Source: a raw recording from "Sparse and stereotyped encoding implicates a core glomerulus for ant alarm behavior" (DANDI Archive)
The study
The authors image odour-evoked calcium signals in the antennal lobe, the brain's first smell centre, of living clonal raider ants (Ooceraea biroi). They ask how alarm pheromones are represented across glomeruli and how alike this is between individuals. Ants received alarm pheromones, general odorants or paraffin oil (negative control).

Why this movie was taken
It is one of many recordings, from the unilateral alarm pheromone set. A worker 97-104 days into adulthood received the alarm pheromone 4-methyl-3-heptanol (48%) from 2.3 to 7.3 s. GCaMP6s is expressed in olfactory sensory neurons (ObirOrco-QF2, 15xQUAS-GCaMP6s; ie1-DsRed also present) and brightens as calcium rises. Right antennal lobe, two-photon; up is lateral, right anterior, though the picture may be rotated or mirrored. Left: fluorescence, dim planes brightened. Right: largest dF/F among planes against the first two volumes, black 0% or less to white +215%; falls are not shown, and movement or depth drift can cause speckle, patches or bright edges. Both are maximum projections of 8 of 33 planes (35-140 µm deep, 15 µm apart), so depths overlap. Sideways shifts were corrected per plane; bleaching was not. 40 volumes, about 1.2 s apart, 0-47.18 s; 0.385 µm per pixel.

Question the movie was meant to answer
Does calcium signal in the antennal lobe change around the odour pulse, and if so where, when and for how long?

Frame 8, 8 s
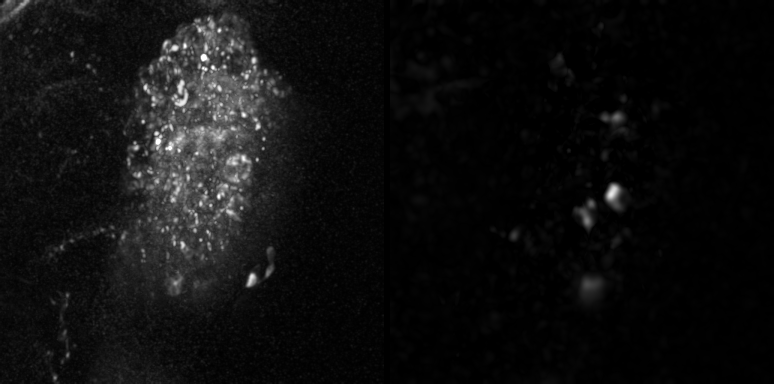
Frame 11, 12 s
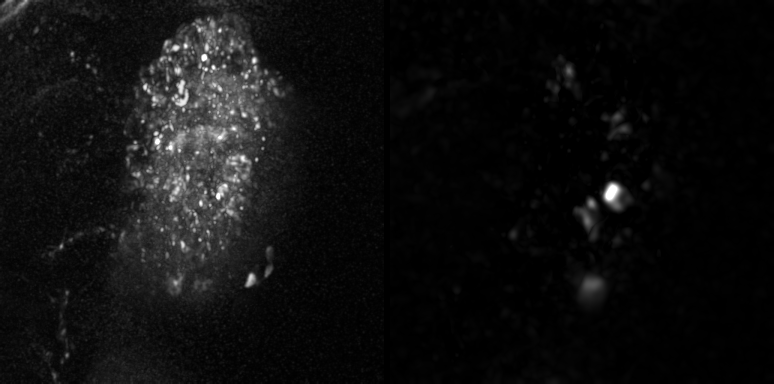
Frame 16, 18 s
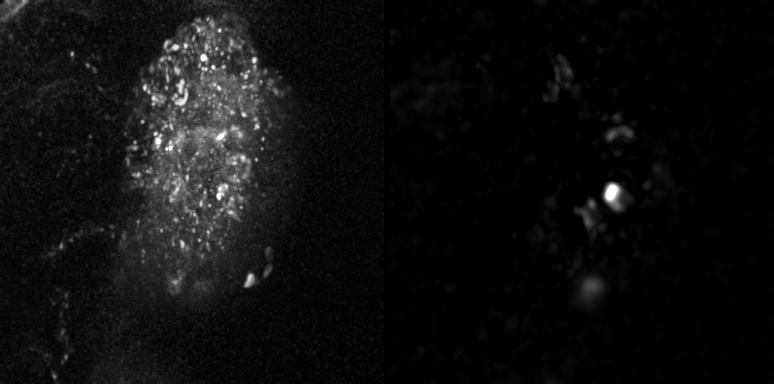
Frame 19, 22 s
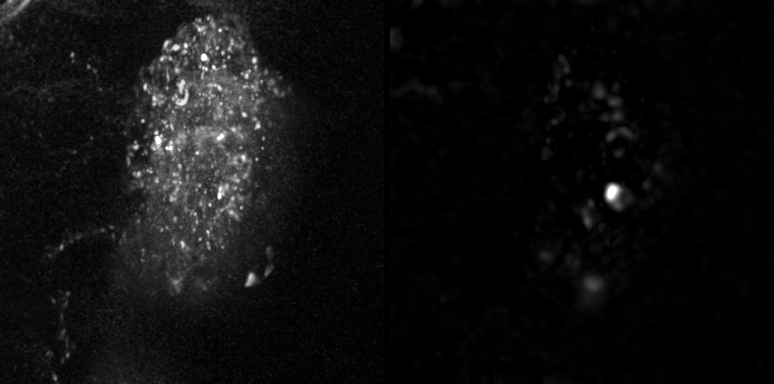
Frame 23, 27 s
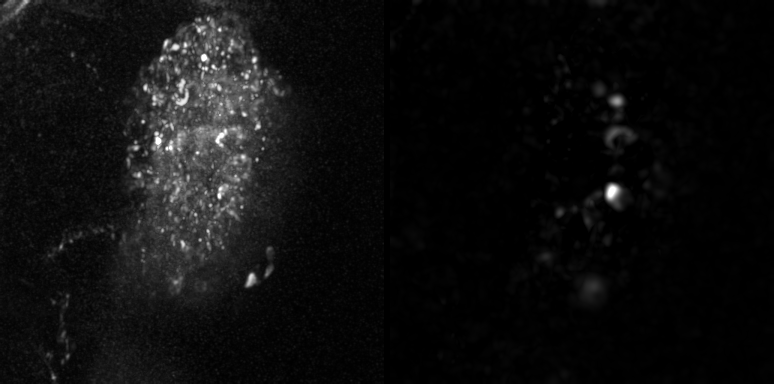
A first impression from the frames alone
One compact sensory input stays high almost 40 s after a 5 s alarm pheromone pulse. In the frames, the core climbs steeply at 7-8 s, saturates the dF/F scale from about 10 to 30 s, keeps its position, and is still near +105% at 47 s. It keeps gaining after odour offset, which slow GCaMP6s decay alone would not readily produce. Inference: sensory terminals may carry a lasting alarm signal, through slow ligand release, sustained receptor current or slow presynaptic calcium clearance. The earlier summary says the core recurs in a second recording of this ant. Lingering vapour is the main rival explanation.

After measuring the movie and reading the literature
Ant smell-centre spot glows long after alarm odour
After a 5-second puff of alarm pheromone, a tiny spot in the ant's first smell centre fades so slowly that it is still bright 40 seconds later; the same slow fading of the brightest spot was seen in all four recordings with this odour (three ants), and lingering scent is the likeliest cause, but nobody measured the scent at the antenna in these recordings.

What is missing comes first: vapour at the antenna, antennal spikes, a paraffin oil movie, a clean general odorant and the full z-stack were not available. The cause of the long signal is therefore untested, and what follows separates what is seen from what is inferred.

Seen: a compact spot, most likely one glomerulus, responds strongly to 4-methyl-3-heptanol and is still about +84-97% above baseline near 47 s. It is far above random lobe positions, holds its place and recurs at the same place in a second trial. The brightest spot takes more than 30 s to half-fall in 4 of 4 heptanol movies, three ants; it stays above 30% of peak to the end near the core in 3 of 4, and in the fourth is down to 7%. The flat plateau is clipping; the unclipped rim peaks near 16 s and is half gone by 30 s.

The argument that it 'keeps gaining after odour offset' is weak. Of 33 responding heptanol spots, all 17 with quiet baselines reach a quarter of their peak at 7.3-8.5 s, about 5 s after the nominal valve time. The authors' follow-up methods take frames 9-14 as the peak, so late peaks are routine. Against this, the core in this movie, unlike its repeat, already shows +24-47% at 2.4-6 s, by early response or small movement.

Inferred: a high-affinity input saturated by 48% odour that washes out slowly, read by slow GCaMP6s. At the registered core place, 3% ketone gives a smaller response that is half gone by about 20 s and at most +16% at the end even after correcting for dimming. That argues against a built-in memory of this place, but it is one trial, odour and dose both differ, and the projection cannot prove the same glomerulus. Several measurements are unhelpful to this reading: only 7 of 17 quiet spots are slow; spots in one movie differ in half-fall; larger responses lasted reliably longer only in the ketone movie, not in the three heptanol movies tested; and matched-level decay rates overlap. I therefore give slow wash-out about 60%, with receptor- or terminal-specific persistence open.

Stimulus-outlasting calcium in fly sensory axons is known (PMC5960692). The nearest opened paper, PMC11265976, says it plots alarm-glomerulus time courses that include the earlier 90-day data and remarks on slow decline for another odour. What remains new is the undiscussed slow fall in single heptanol trials. The source paper itself could not be opened.

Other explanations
1) Receptor- or terminal-specific persistence (slow ligand release, sustained current, slow calcium clearance), about 30% as a real contribution. For: quiet spots in one recording half-fall anywhere from 16.9 to 43.6 s under one stimulus, and response size did not reliably predict duration in heptanol movies. Against: same registered place falls to zero with ketone (dose and odour both differ). Not decided: between 85 and 35%, tau 13.2 +/- 3.2 s (ketone) versus 22.3 +/- 8.3 s (heptanol repeat), overlapping. 2) Depth drift or movement, about 5% for the core. For: late patches (226,101; starts 21.8 s) and the arc at (222,134) look like drift, and early core signal at 2.4-6 s could be small motion; no z-stack to test. Against: stimulus-locked steep rise, fixed place, repeat at the same place in 878. 3) Display clipping and fixed baseline: explain the flat plateau, not the signal at 47 s. 4) A spontaneous calcium event: about 2%, against stimulus-locked repetition in 4 of 4 heptanol movies.

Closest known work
Nearest opened: PMC11265976 (same lab, preparation, odours, reporter; plots time courses including data from this dataset; notes slow decline for 3-hexanone in PGb of old ants). Left as new: only that the brightest heptanol spot takes over 30 s to half-fall in 4 of 4 single trials (3 ants), which that text does not discuss. PMC5960692 (opened): Drosophila sensory axon calcium classed as on, off or prolonged, with PID-checked near-rectangular pulses and suction; so stimulus-outlasting axonal calcium is known; most positive responses there reached baseline within the 20 s recording; different species and reporter (GCaMP1.3). PMC9941220 (opened in passages): identifies the two alarm pheromones; persistent attraction to heptanol; no imaging. PMC4994068 (not opened; abstract only): intense odour gives sustained peripheral responses in flies. PMC8471180 (opened in passages): antennal cleaning and alarm responses; no clearance kinetics. PMC10334690: could not be opened.

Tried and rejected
Could processing have produced it? Clipping makes the plateau. The right panel takes the largest dF/F of 8 planes, which biases low signals upward (random median 1.5%), merges depths and can turn depth drift into late patches; I cannot rule this out for the early 2.4-6 s signal or for spot identity, but it does not readily give a stimulus-locked rise and +97% tail at one place that repeats. Bleaching lowers, not raises, the tail. Nothing was time-averaged; 8 of 33 planes are shown. Matched-level decay test: not decisive. Size-duration test: mixed. Isopropanol control: a quarter of the lobe area changes and correlation with frame 1 falls from 0.94 to 0.7, versus 0.87-0.91 in the main movie, so movement or very broad activation confounds it; PMC11265976 reports very broad isopropanol responses in young, not old, ants. Reconstructed clipped peak: rough. PMC5524537 on adsorption: no match. Last two searches refused for quota, so the search for 'super-sustained' receptor responses is incomplete.

